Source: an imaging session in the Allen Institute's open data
# A motor cortex that idles in slow waves and earns water in single bursts

In this mouse, the upper layers of motor cortex did not fall silent while the animal waited. They pulsed. Every second and a half the whole recorded patch brightened and dimmed together, sometimes for an entire ten-second trial. Reward came when this idling gave way to a different kind of event: a surge across many cells, within which one chosen neuron fired a large burst. That neuron was connected to a water spout, and one burst was usually enough to bring the spout to the mouth.

Performance sagged and then recovered over the session. The bursts did not grow, and what changed was how often the circuit produced one. The chosen neuron also had a second habit, which earned nothing. Just after the mouse stopped drinking it often burst again, this time nearly alone among the recorded cells.

## The circuit and the task

Excitatory neurons in layer 2/3 of motor cortex combine input from sensory cortex, thalamus and one another, and pass the result to the deeper layers that command movement. A brain-computer interface tests how flexibly this network can drive one of its own members. The experimenter picks a "conditioned neuron" and makes reward depend on that cell alone. In published work on this task, mice raise the cell's activity within tens of trials while most surrounding cells change little (Daie et al., 2026, bioRxiv preprint, PMC12991118).

Here a six-month-old female mouse sat head-fixed in a tube. Her excitatory neurons carried the slow calcium indicator GCaMP6s and were imaged 19 times a second, 125 µm deep in primary motor cortex. The recording follows the conditioned neuron and 26 hand-picked neighbours in a field 0.8 mm across. Activity is given as ΔF/F, the rise in fluorescence over rest, so that 1 means a doubling. Each trace includes some glow from the surrounding axons and dendrites, the neuropil.

A trial could start only after the conditioned neuron had stayed below a threshold for half a second. After a cue, fluorescence above that threshold stepped a water port toward the mouse, with a lag of about 0.15 s. Nine steps covered the 6 mm, and the limit was 10 s. Licks registered only when the tongue touched the port. The mouse succeeded on 92 of 113 trials in 23 minutes. A recording of nearly four minutes, made before the task, serves for comparison.

This session also had a pulse of blue light after every trial, typically 2 s long. It is logged as optical stimulation, but its target is not recorded. The microscope was blind while it shone and unreliable for over a second afterwards. No trial went without it, so its effect on the circuit cannot be isolated.

## 1. The waiting cortex oscillates at 0.64 Hz

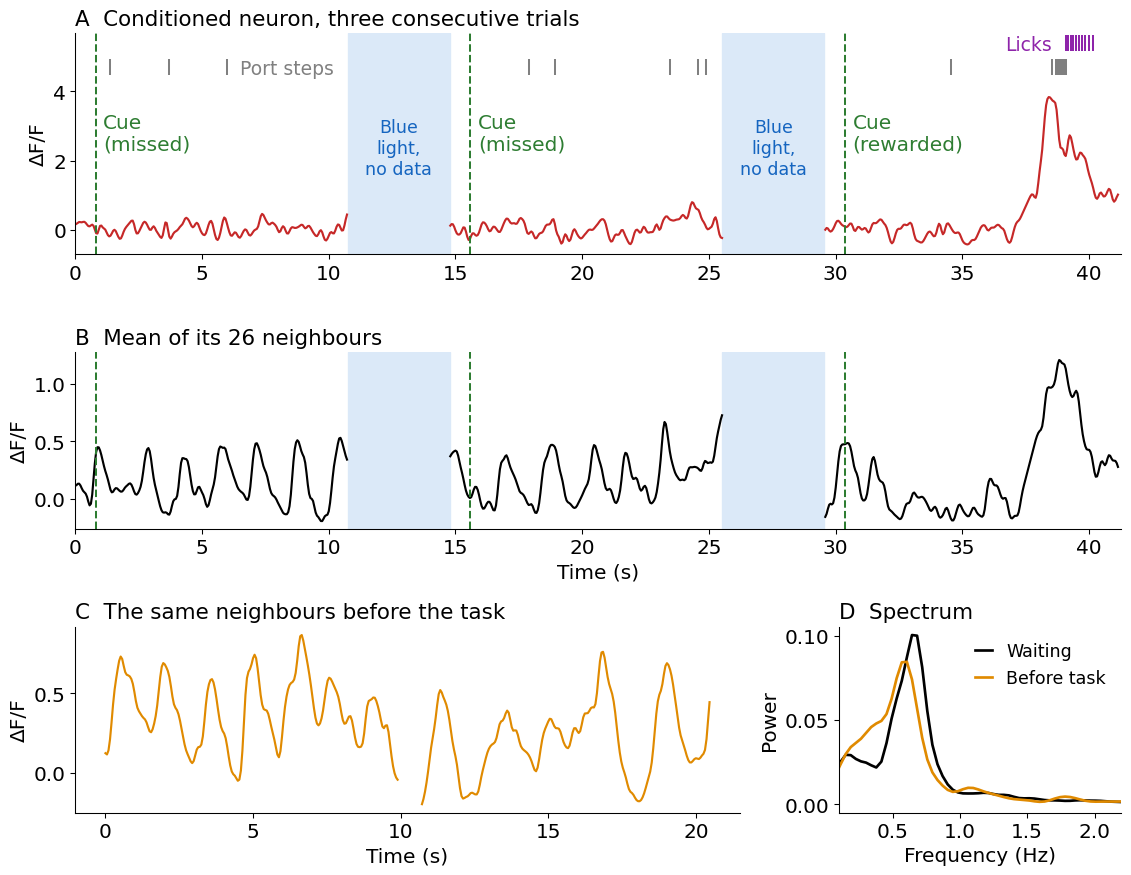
Panels A and B show two missed trials and then a success. During the misses the conditioned neuron stays near rest while the field rises and falls in regular waves. Across 42 quiet waits longer than 4.5 s, the rhythm peaked at 0.64 Hz. A typical cycle swung the neighbours' mean by 0.54 ΔF/F, rising in about 0.6 s and falling in about 0.9 s. Every cell's trace carried it, nearly all within about 60 ms of the common wave.

The rhythm was already running, at 0.61 Hz, before the task and its light pulses began. The cue did not measurably reset its phase. Brain movement is an unlikely source, because displacement along any axis accounted for at most 3% of its variance, although movement was sampled only about once a second. The fast rise and slower fall also suit a calcium signal.

The wave added a broadly similar amount of light to each cell, so much of it probably comes from the neuropil. It should be read as synchronous activity in the local mesh of fibres. It does not show that every cell fired on every cycle. It was nevertheless strong enough to leak into the interface: of 149 stray port steps during quiet waiting, 114 (77%) arose in the upper half of the wave.

Cortex is known to alternate between active and silent phases in drowsiness and quiet rest, as recurrent excitation builds and then wanes. That may be the mechanism here, but an alternative stays open. Some related mouse lines, one with the same indicator transgene, show brief epileptiform discharges at about 0.1 to 0.5 Hz, largest over a region that includes motor cortex (Steinmetz et al., 2017, eNeuro, PMC5604087). The waves here are somewhat faster, but only an electrical recording could settle the matter.

## 2. One late burst wins the trial, and many cells join it

The conditioned neuron did not push the port steadily. On a typical rewarded trial it stayed near rest for seconds, then jumped to a peak of 3.1 ΔF/F, and about four-fifths of the steps fell in the final second. The port arrived a median of 0.74 s after the burst began. The tongue touched it 0.09 s later.

The cue rarely triggered these bursts directly. Of 82 bursts during trials, counted as rises from quiet to above 1.5 ΔF/F, only 8 began within a second of the cue. The neighbours did answer the start of a trial at first, by 0.50 ΔF/F over the first 20 trials, but by only 0.02 thereafter. The median wait for the winning burst was 3.8 s, with most between 1 and 7 s. Misses were mainly trials in which the event never came: 18 of the 21 had no burst, and 15 had no surge among the neighbours either.

When the burst came, the traces of 24 of the 26 neighbours rose with it. Part of that is shared background. With the background estimated from the ten least active neighbours and removed, 13 of the other 16 still rose on average, and about six rose by more than 0.5 ΔF/F on any one burst. Two stood out as partners, jumping at almost the same instant as the conditioned neuron. They were also its two best-correlated cells before the task (correlations of 0.53 and 0.45 then, 0.62 and 0.61 during the task).

The circuit therefore seems to have used a grouping it already had. A plausible driver is a body movement or a bout of arousal that recruits this part of cortex. In keeping with that, the brain sat further from its resting position during bursts than during waiting, about 1.4 µm against 0.7 µm. Limb movements could not be checked.

## 3. Recovery came from more frequent bursts

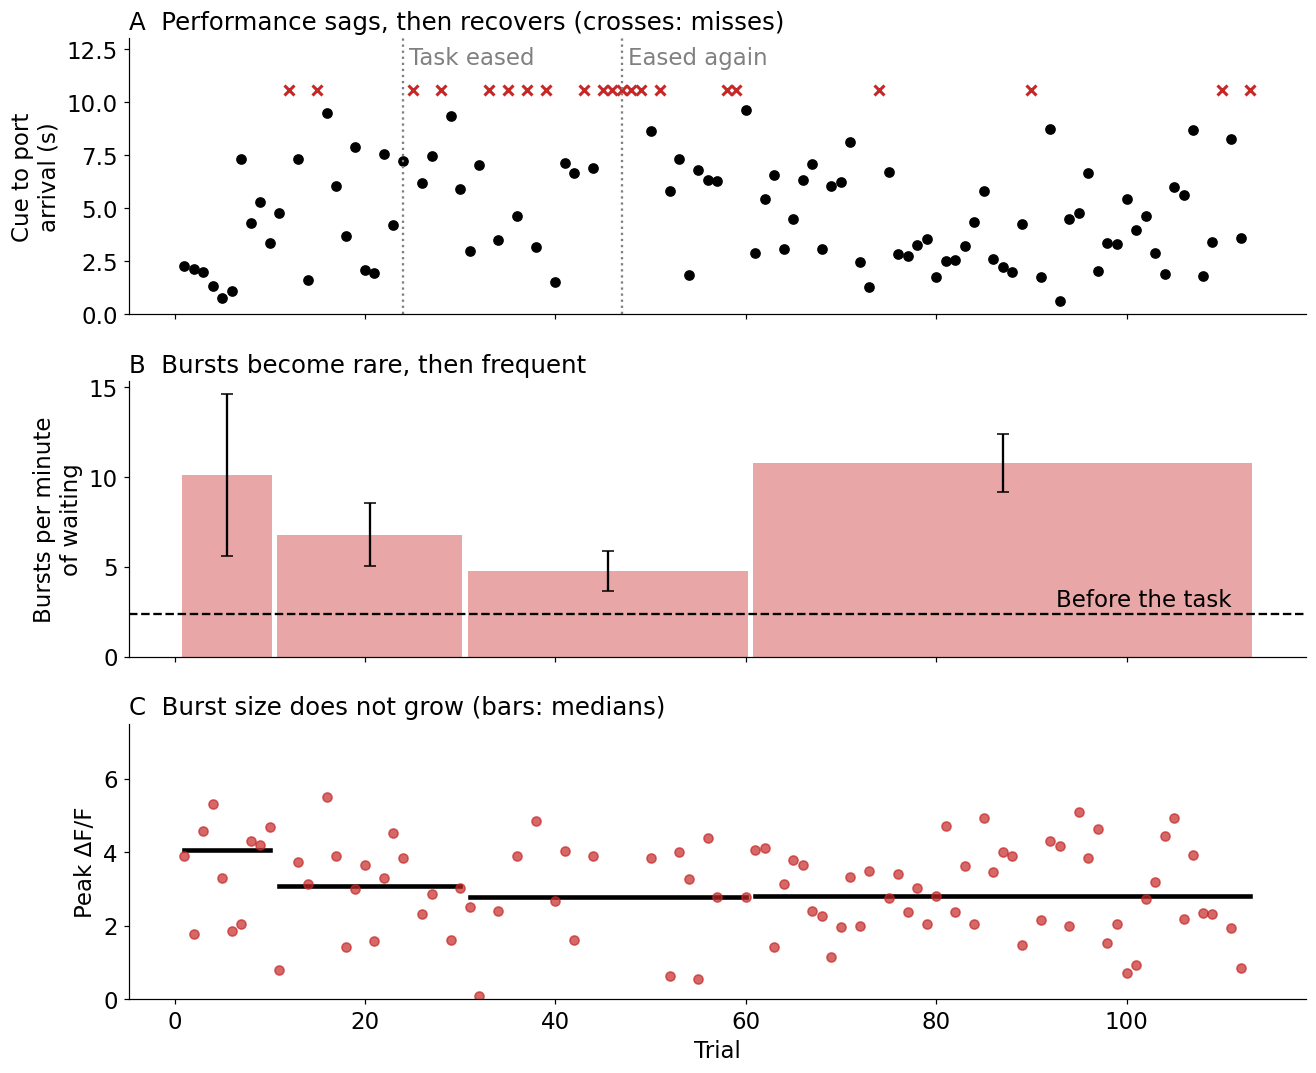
The session was not a simple learning curve. The mouse won all of the first ten trials, in a median of 2.2 s. It then slowed, and won only 17 of trials 31 to 60 (57%). From trial 61 on it won 49 of 53 (92%). Slow and fast trials were more clustered than in any of 500 shuffles of trial order, although these particular boundaries were chosen by eye.

Between the slump and the recovery, the conditioned neuron's burst rate went from 4.8 to 10.8 per minute of waiting. Because a burst usually ends the trial, this largely restates the performance. More telling is that its peak on rewarded trials was 2.8 ΔF/F in both periods. The neighbours' accompanying surge was equally unchanged, at 0.97 and 0.96. Before the task the cell had already produced nine bursts of similar size, about 3 ΔF/F, or 2.4 a minute.

The experimenter eased the threshold at about trials 24 and 47, which explains only part of the recovery. The easing added about a quarter to the drive that a given trace delivered to the port. With the original threshold held fixed, the cell's drive still doubled from slump to recovery. Its resting brightness differed by only about 5% between the two periods, which argues against a change of focus.

The adjustable quantity thus appears to be the chance of leaving the idle state. Surges among the neighbours also went from about 4 to 11 a minute, and the conditioned neuron joined a similar share of them (88% and 80%). The recovery could be learning when to act, or returning alertness, although the slow waves were no smaller than in the slump. The cell's drive was highest in the first ten trials, nearly three times its late level. It was then often active even before the cue (0.7 ΔF/F against 0.1 later), which suggests an aroused start more than a learned skill.

## 4. Neighbours lead on average, but only about half the time

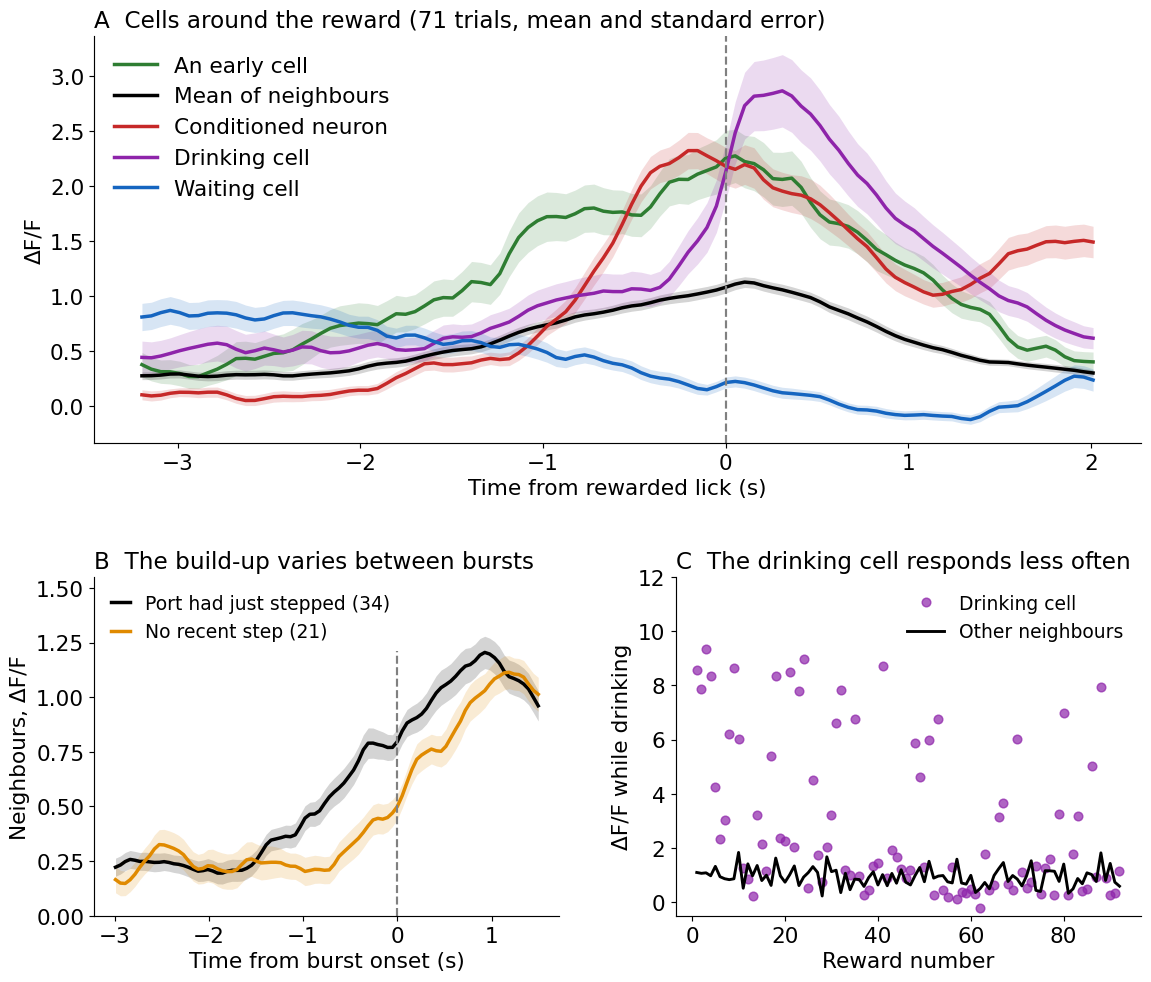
Averaged around the rewarded lick, activity unfolds in order (panel A). The neighbours' mean reached half its rise 1.08 s before the lick. The conditioned neuron followed at 0.73 s, a lag of about 0.35 s (95% interval 0.13 to 0.51 s). One clearly early cell reached halfway at 1.2 s before the lick, and one clearly late cell at 0.1 s. The finer order among cells repeated only loosely between alternate trials.

This is not a fixed preparatory ramp. When surges were picked out from the neighbours alone, the neighbours started first in only 34 of 64 cases. The average lead therefore reflects a subset of events with long build-ups.

Nor did the mix of active cells single out a coming burst. Between 0.8 and 0.3 s beforehand, the pattern across neighbours could be told from an ordinary crest of the slow rhythm with a score of 0.80, where 0.5 is chance. But arbitrary moments of waiting scored 0.68 against crests, and against equally bright moments with no burst the score fell to 0.54. Earlier than about 0.8 s, the neighbours gave no useful warning. The phase of the preceding waves did not predict the burst either.

The long build-ups went with movement of the port (panel B). Among 55 bursts that ended a long wait, 34 were preceded by a stray step in the previous 1.5 s. In these the neighbours had already risen by 0.41 ΔF/F half a second before the burst. In the other 21 they had risen by only 0.06.

The step was probably a result of the build-up. The field had already brightened by 0.30 ΔF/F when the port first moved, and a brighter background lifts the conditioned neuron's trace toward threshold. After isolated steps the field was not reliably brighter than after moments with the same recent history and no step (0.46 against 0.40 ΔF/F). One guess is that the surge accompanies a movement, perhaps licking at a port still out of reach, and that the conditioned neuron joins it at a variable point.

## 5. One cell is active in waiting and shuts down for action

One neighbour behaved in the opposite way to the rest. This "waiting cell" averaged 1.0 ΔF/F around the start of trials and 0.76 during quiet waiting. It followed the slow rhythm more strongly than any other cell, with about twice the typical fractional swing and a lag of about 0.1 s.

As the surge gathered, it faded. Its average decline began nearly two seconds before the rewarded lick, and during drinking it sat at 0.02 ΔF/F. It was lower during drinking than during the preceding wait on 82 of 87 trials. It also dipped by 0.32 just after the cue. That dip is harder to interpret, because on most trials the cue came a fixed time after the blue light.

Background contamination cannot produce the shutdown, because the surrounding tissue was brightening as this cell dimmed. The cell shows that the surge changes which neurons are active, beyond making the field brighter. It may depend on the synchronous input of the slow waves and lose that input when they stop. It may instead be silenced by local inhibition. There is a precedent in whisker motor cortex, where layer 2/3 neurons on average hyperpolarise as movement begins (Sreenivasan et al., 2016, Neuron, PMC5196025).

## 6. A cell that fires at drinking responds less and less often

The latest cell in the sequence rose sharply as the tongue reached the port and peaked about 0.3 s later. This "drinking cell" gave very large responses on some trials and little on others (panel C above). It exceeded 3 ΔF/F on 12 of the first 20 rewards but only 5 of the last 20. Its mean response fell from 4.6 to 1.9, with a rank correlation of −0.44 across all 92 rewards. Two other cells declined more weakly, and one grew.

The mouse was not licking less: it made 8.8 licks in the first second in both periods. The other neighbours' mean fell only from 1.04 to 0.93. The cell did dim by about 15% at rest, but it could still reach 7.9 late in the session, against 9.3 early. It mainly lost reliability.

The cell is not a water detector. It also fired strongly with a few unrewarded licks, and 14 of its 53 large events came with no tongue contact at all. It may follow a particular reach or posture that accompanied eager early drinking, or an input that weakens as thirst is satisfied. Both are guesses.

## 7. After drinking, the conditioned neuron bursts again, nearly alone

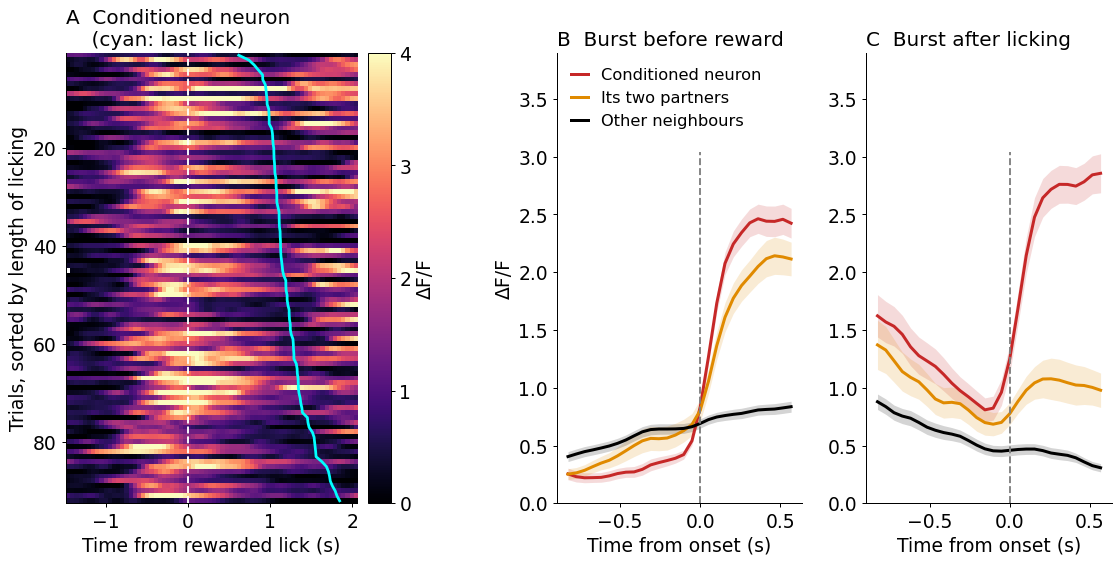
The mouse drank in bouts of about 1.2 s, at eight licks a second, and the conditioned neuron's signal decayed during them. Then, on 39 of 92 rewarded trials (42%), it rose again by at least 1 ΔF/F. This second burst peaked at 3.0, as high as the one that had won the water. The count is probably low, because the blue light ended the view about 2 s after reward.

Second bursts began a median of 0.28 s after the last lick, and 38 of the 39 began after licking had stopped. Pairing the same bursts with other trials' lick bouts gave 33 on average (p = 0.002). Longer bouts went with later bursts (correlation 0.42). The link is loose, however, since the bursts were no more tightly timed to the last lick than to the reward. A similar pair, first with the partners and then without, also appeared once before the task, so drinking may not be required.

The cell's company was different the second time. At the onset of the winning burst, the conditioned neuron rose by 2.0 ΔF/F and its two partners by 1.4. At the second burst it rose by 1.8 and the partners by only 0.2. The neighbours' mean went on falling, almost as it did on trials with no second burst. One other trace, which barely moved at the onset of the first burst, rose by 0.7 at the second. The brain was no more displaced than on trials without a second burst, so motion is an unlikely cause.

The conditioned neuron can therefore fire at full strength without a fresh surge, and its partnership is specific to the occasion. One explanation is that it receives at least two effective inputs. One is widely shared and arrives before reward. The other is narrower and arrives as drinking ends, perhaps with a readjustment of the mouth or paws. Release from inhibition during licking could also contribute.

## What the session suggests

The task asked for one neuron, and in the wake of a surge the circuit could activate that neuron with little company. Yet it mostly earned water with a broad event, built on partnerships that predated the task, and recovered its performance by producing that event more often. Nothing in the task penalised the extra cells. This need not conflict with the sparse learning reported for the same task, which concerns the cells that change over trials, while many more may take part in each trial.

These are observations from 27 selected cells in one mouse on one day, with no direct measure of arousal or body movement. They suggest that success at a single-neuron interface can depend as much on when the cortex leaves its idling state as on how strongly the chosen neuron can fire.

